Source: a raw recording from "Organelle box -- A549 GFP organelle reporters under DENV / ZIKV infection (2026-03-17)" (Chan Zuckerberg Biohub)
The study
Live human lung adenocarcinoma cells (A549), each well carrying one GFP-tagged organelle marker, were imaged every 6 h on a spinning-disk confocal in two uninfected wells, a Dengue virus well and a Zika virus well. The collection allows the same marker to be compared across these conditions.

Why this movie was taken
It is one of 8 Zika fields with this marker, all from well D3; fields of one well may overlap and are not independent replicates. It was not chosen for what it shows. Left: GFP-tagged ACTB, marking the actin cytoskeleton, as a maximum projection that may not span the cells' whole depth (gamma 0.7, fixed contrast; the brightest parts can saturate). Right: label-free phase reconstructed from brightfield, one plane. There are 5 frames, at 0, 6, 12, 18 and 24 h after the first; filming began a few hours after virus was added, dose not given. Scale 0.353 µm per pixel. No channel reports which cells are infected. Cells can move, divide or detach unseen between frames. Bleaching, drift and focus are uncorrected.

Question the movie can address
Over 24 h in a Zika-exposed well, do the GFP-actin signal, cell shape, cell number or phase texture change, and how does this compare with the uninfected and Dengue wells?

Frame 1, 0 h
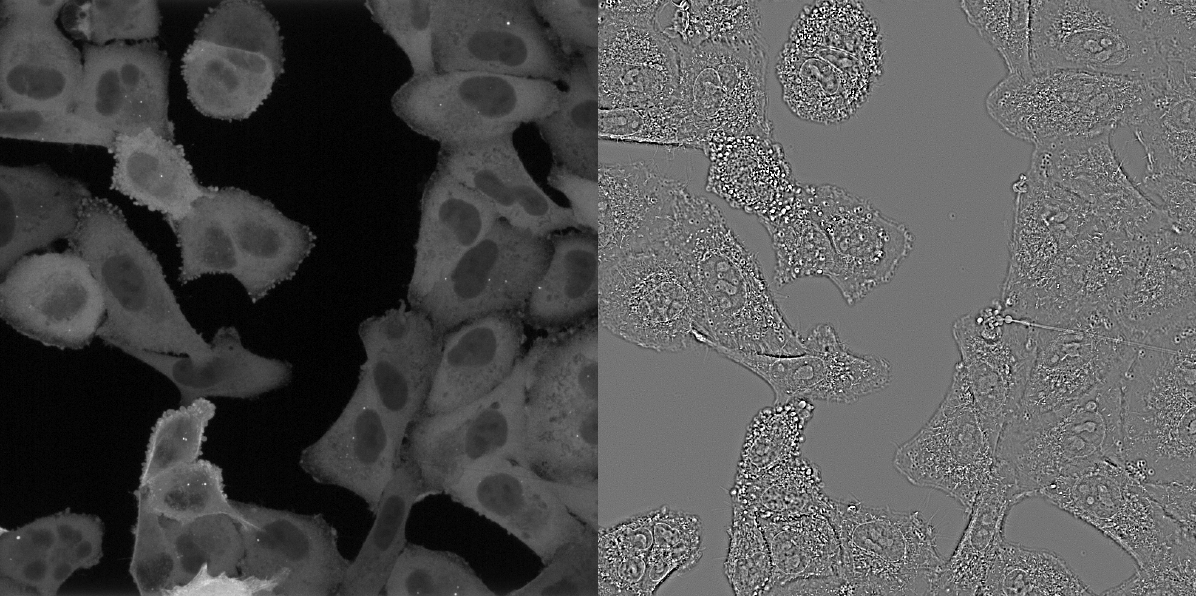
These A549 cells are lung epithelial cells whose shape depends on a shuttle between soluble actin monomers and filaments: filaments push out edges, myosin pulls on them as cortex and bundles, and junctional actin joins neighbours. GFP-ACTB reports both pools. Here most of it is diffuse in the cytoplasm and lower in the nuclei, with few clear stress fibres, so much of the tagged actin is probably monomeric or in mesh too fine to resolve; tagged actin often enters bundles poorly.

The cells form spread, touching islands around open substrate and cover about two thirds of the field. Many free margins carry small actin-containing knobs, either short protrusions or blebs, densest on the brighter, more compact cells, whose phase texture is also coarse and granular. A few cells show a bright cortical line or scattered puncta of unknown identity. Brightness differs from cell to cell, which could reflect expression, thickness or filament content.

Zika replicates on ER membranes and in other cells can rearrange actin (PMC8379325); in A549 cells, rounding and detachment have been reported from about 24 h after infection (PMC9431523). The compact, knobbly state is no sign of virus: cells in the uninfected wells show the same knobs and coarse texture in their first frames. More probably these cells are stressed, still spreading or recovering from handling. They set the baseline for the next 24 h.

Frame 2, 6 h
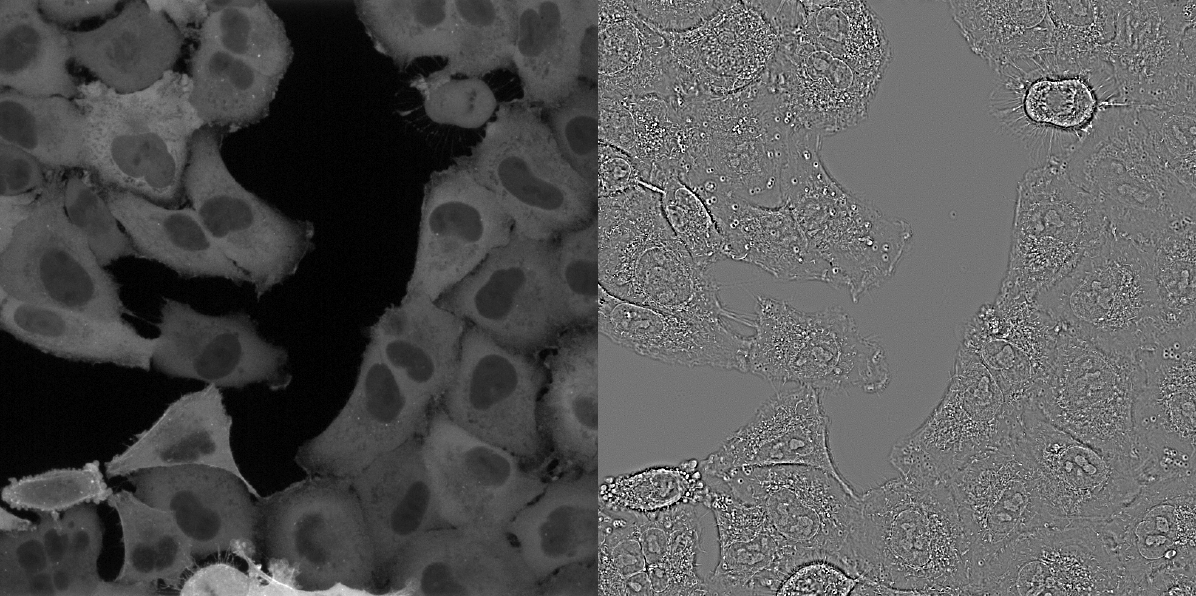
The cells have shifted from compact, knobbly margins toward spreading and crawling. Most edges that carried knobs are now smoother or bear fine spikes and small ruffles, and the islands have grown from about 67% to 76% of the field. The bright, granular cell in the left-hand island shows it best: it has flattened into a broad sheet. This probably reflects actin polymerisation and adhesion taking over from weakly supported, possibly blebbing cortex. Phase granularity has also eased in many cells, so the earlier state looks largely reversible. Uninfected wells also spread and lose knobs over this interval, which favours recovery from plating or handling over viral injury.

Two other bright cells diverge. One, probably one of the earlier compact pair, is now triangular, with actin lining its concave free edges, as expected of contractile cables strung between adhesions. Another stays narrow and knobbly with a bright cortex.

At the right-hand island, a rounded cell held by retraction fibres contains two parallel bands in phase, probably separating chromosomes in anaphase. A very bright cell cut by the lower edge of the field has also rounded, with short fibres to its neighbours, so it too may be dividing. Division therefore continues in this well, though these cells' infection status is unknown. No widespread rounding or loss is visible.

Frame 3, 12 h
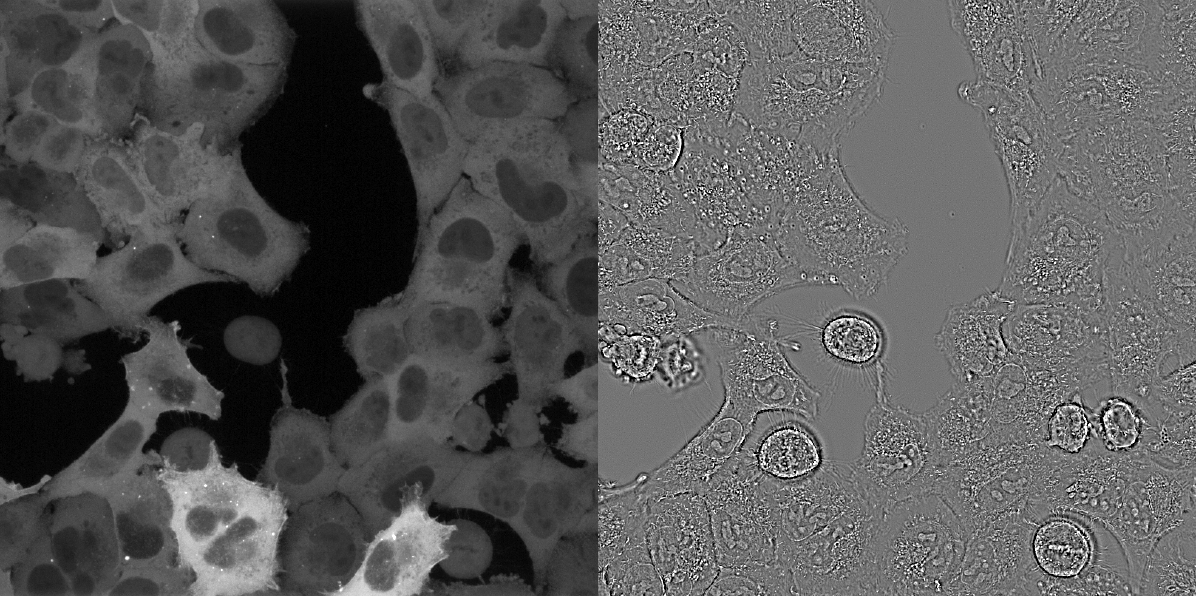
Several cells have rounded up since 6 h, most of them to divide rather than because of viral damage. In at least two round cells, phase or GFP-ACTB shows a bar like a metaphase plate. Tagged actin fills these cells almost evenly, as expected once the nuclear envelope breaks down and a contractile cortex rounds the cell; retraction fibres keep their grip on the substrate. The round cell in the gap shows no clear bar but also lacks a nuclear outline; it may be the dim crawling cell last seen there. Within the right-hand island, two small round bodies lie side by side, joined by thin strands, probably daughters late in cytokinesis.

Earlier divisions have probably finished. Spread cells line the margin where the anaphase cell was, and the flattened bright cell of the left-hand island has been replaced by two equally bright neighbours.

At the left-hand gap, a ragged, blebbing cell has a smaller lobed body beside it. Its rounder part contains a plate-like bar in phase, with a matching slit in GFP-ACTB, so a blebbing mitosis is at least as likely as death.

A very bright, spiky cell with two or three nuclear profiles now occupies the place of the bright cell that had rounded at the lower edge, so it may be its two daughters, not yet apart. It and several neighbours carry brighter actin puncta, which could be endocytic patches or aggregates of tagged protein. Most other cells remain spread and joined.

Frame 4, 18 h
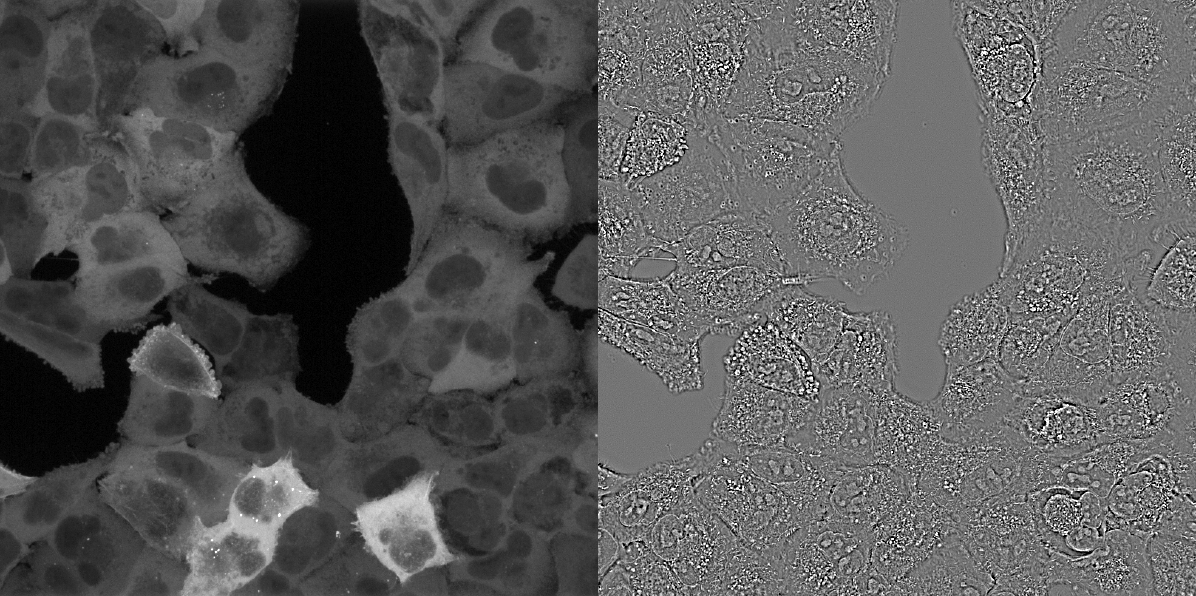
Most rounded cells have gone back to a spread, adherent state, which fits completed mitosis far better than virus-induced rounding. Where the dim round cell sat in the gap, two equally dim, flat cells now lie side by side, probably its daughters. As actin pushes out their edges and new adhesions form, the lower gap closes, the islands join and cells cover about 84% of the field. A flat, wedge-shaped cell occupies the place of the ragged cell at the left-hand gap, so that cell may have respread, though unseen detachment remains possible.

Other cells are changing inside. Phase texture has coarsened again across much of the field. In the elongated cell at the right-hand edge of the upper gap, GFP-ACTB has turned patchy around the nucleus while the phase texture became coarse and sharply rimmed. The cell facing the gap has begun to blur its nuclear outline inside a granular ring. In the right-hand island, where the paired bodies and a metaphase cell were, some cells stay small and coarse, and crescents poor in GFP-ACTB curve around rimmed bodies. These could be vacuoles or tightly overlapping cells; virus, stress or crowding could each contribute.

One cell beside the left-hand gap, probably the former triangular crawler, is now compact. A bright cortical line runs inside a row of rounded knobs, favouring blebs pushed out by a contractile cortex. The bright multinucleate cell now has two lobes, each with a nucleus, as expected of daughters separating late; its puncta persist.

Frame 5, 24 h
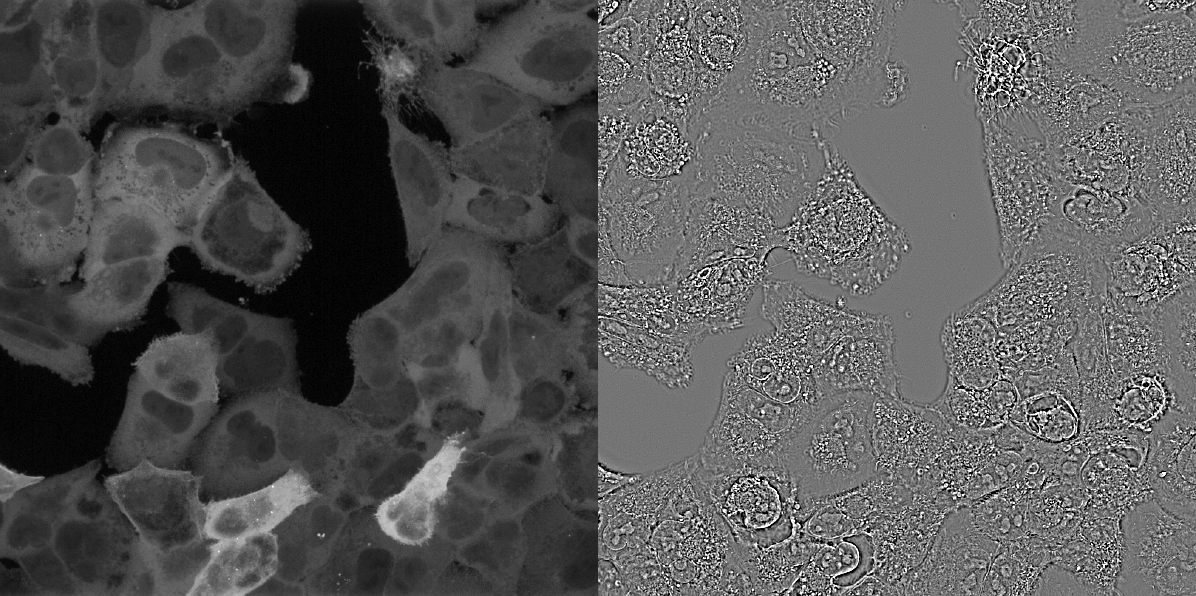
Cells are now diverging: most stay spread and joined, but many coarsen inside and one appears to be collapsing. At the right-hand side of the upper gap, the elongated cell that was already coarse in phase is now a small, dense, ragged body with strands of GFP-ACTB around it, as if the cell contracted and left retraction fibres. This is the best candidate for death, though nothing shows that virus caused it.

The blebbing cell beside the left-hand gap has apparently respread, with a dimmer, finely spiked margin, so its contractile state was reversible. It now shows two small nuclei, so it may have divided unseen. The bright two-lobed cell is now two elongated cells, and its bright neighbour has also elongated, consistent with crawling.

The cell facing the gap has lost contact with some neighbours. GFP-ACTB has fallen by about half in a wide zone around its nucleus, leaving an actin-rich rim outside it and one brighter patch beside the nucleus; the zone is densely granular, possibly crowded membranes or vacuoles. Zika packs the central ER into dense tubular matrices in other cells (PMC7708840) and can cause ER-derived vacuoles (PMC6971992), but stress could look similar. More rimmed, crescent-like bodies appear in phase, perhaps vacuoles or overlapping cells; GFP-ACTB is low in several, though above bare substrate.

Collapse stays local, but coarse phase texture is now widespread. A second field of this well coarsens similarly, whereas a Dengue field rises only slightly and uninfected fields do not. That fits a Zika effect without proving one.

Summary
A549 cells balance actin polymerisation, which pushes out edges, against myosin contraction of cortex and bundles. GFP-ACTB reports monomers and filaments together, and stays mostly diffuse here.

At 0 h, many free margins carry knobs, probably blebs or short protrusions. By 6 h most have become smoother or finely spiked, and cells spread over open substrate. Two cells at 6 h and several at 12 h round up, most while retraction fibres keep them attached. Phase or GFP-ACTB shows chromosome bands, plate-like bars or paired daughters in some, identifying mitosis. By 18 h, flat neighbours occupy most of their places, so adhesion and spreading have resumed and the lower gap has closed.

From 18 h the cell interiors change. Phase texture coarsens across much of the field, rimmed crescents appear, and by 24 h a cell facing the gap has a broad perinuclear zone of low GFP-ACTB. A coarse cell beside the upper gap collapses into a ragged body, possibly dying, while a blebbing cell apparently respreads. Most cells remain attached and joined.

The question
In this field, cell shape changes clearly: margins lose knobs (0 to 6 h), cells divide (6 and 12 h), then respread (18 h). Cells cover 67% of the field at 0 h and 84% by 18 h, and rise by eye from roughly 40 to 60, through division and probably entry from outside. Median GFP-ACTB within cells ends about 10% below its start. Phase granularity dips at 6 h, then rises by nearly half by 24 h.

I compared a second Zika field, one Dengue field and three uninfected fields, one of which ends at 18 h. Spreading, early knobs and mitosis occur in all three conditions, so none is a Zika effect. GFP-ACTB also ends 10 to 14% lower in the 24 h uninfected and Dengue fields, so its fall may be bleaching or thinning. Late coarsening differs: median granularity from 6 to 24 h rises about 45% here and 40% in the other Zika field, against 10% in the Dengue field and 5% in one uninfected field. The other two uninfected fields fall, one partly through softer focus. Rimmed crescents and collapsing cells also occur in the second Zika field at 24 h; I saw no such crescents in the uninfected fields. This suggests a Zika effect by 18 to 24 h, but it rests on few fields, one Zika well and no infection marker.

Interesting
1. The gap-facing cell blurs its nuclear outline inside a granular ring at 18 h, and by 24 h GFP-ACTB has fallen by about half in a wide granular zone. This could be expanded ER, a viral replication zone or stress vacuoles; Zika condenses the central ER in other cells (PMC7708840). The pattern is fairly certain, its cause is not. Stain for Zika envelope or NS proteins, double-stranded RNA and ER, and score uninfected wells too.

2. Crescent-rimmed bodies appear in phase at 18 h, partly where a mitotic cell had been, and are more numerous at 24 h. GFP-ACTB is low in several but above bare substrate. They could be large vacuoles, as ER-derived ones are known with Zika (PMC6971992), overlapping cells or one cell inside another (entosis). Confidence in any of these is low; z-stacks with membrane, ER and lysosome dyes would separate them.

3. Clear mitotic figures occur at 6 and 12 h, but I recognise none at 18 or 24 h, and none at those times in the second Zika field, although one respread cell here may have divided unseen. Two uninfected fields still show rounded or paired dividing cells at 18 and 24 h, as does the Dengue field at 18 h. Infection-related arrest, crowding or chance could explain this; the counts are very small. Imaging every 10 minutes with a DNA marker, followed by viral staining, would test it across conditions.

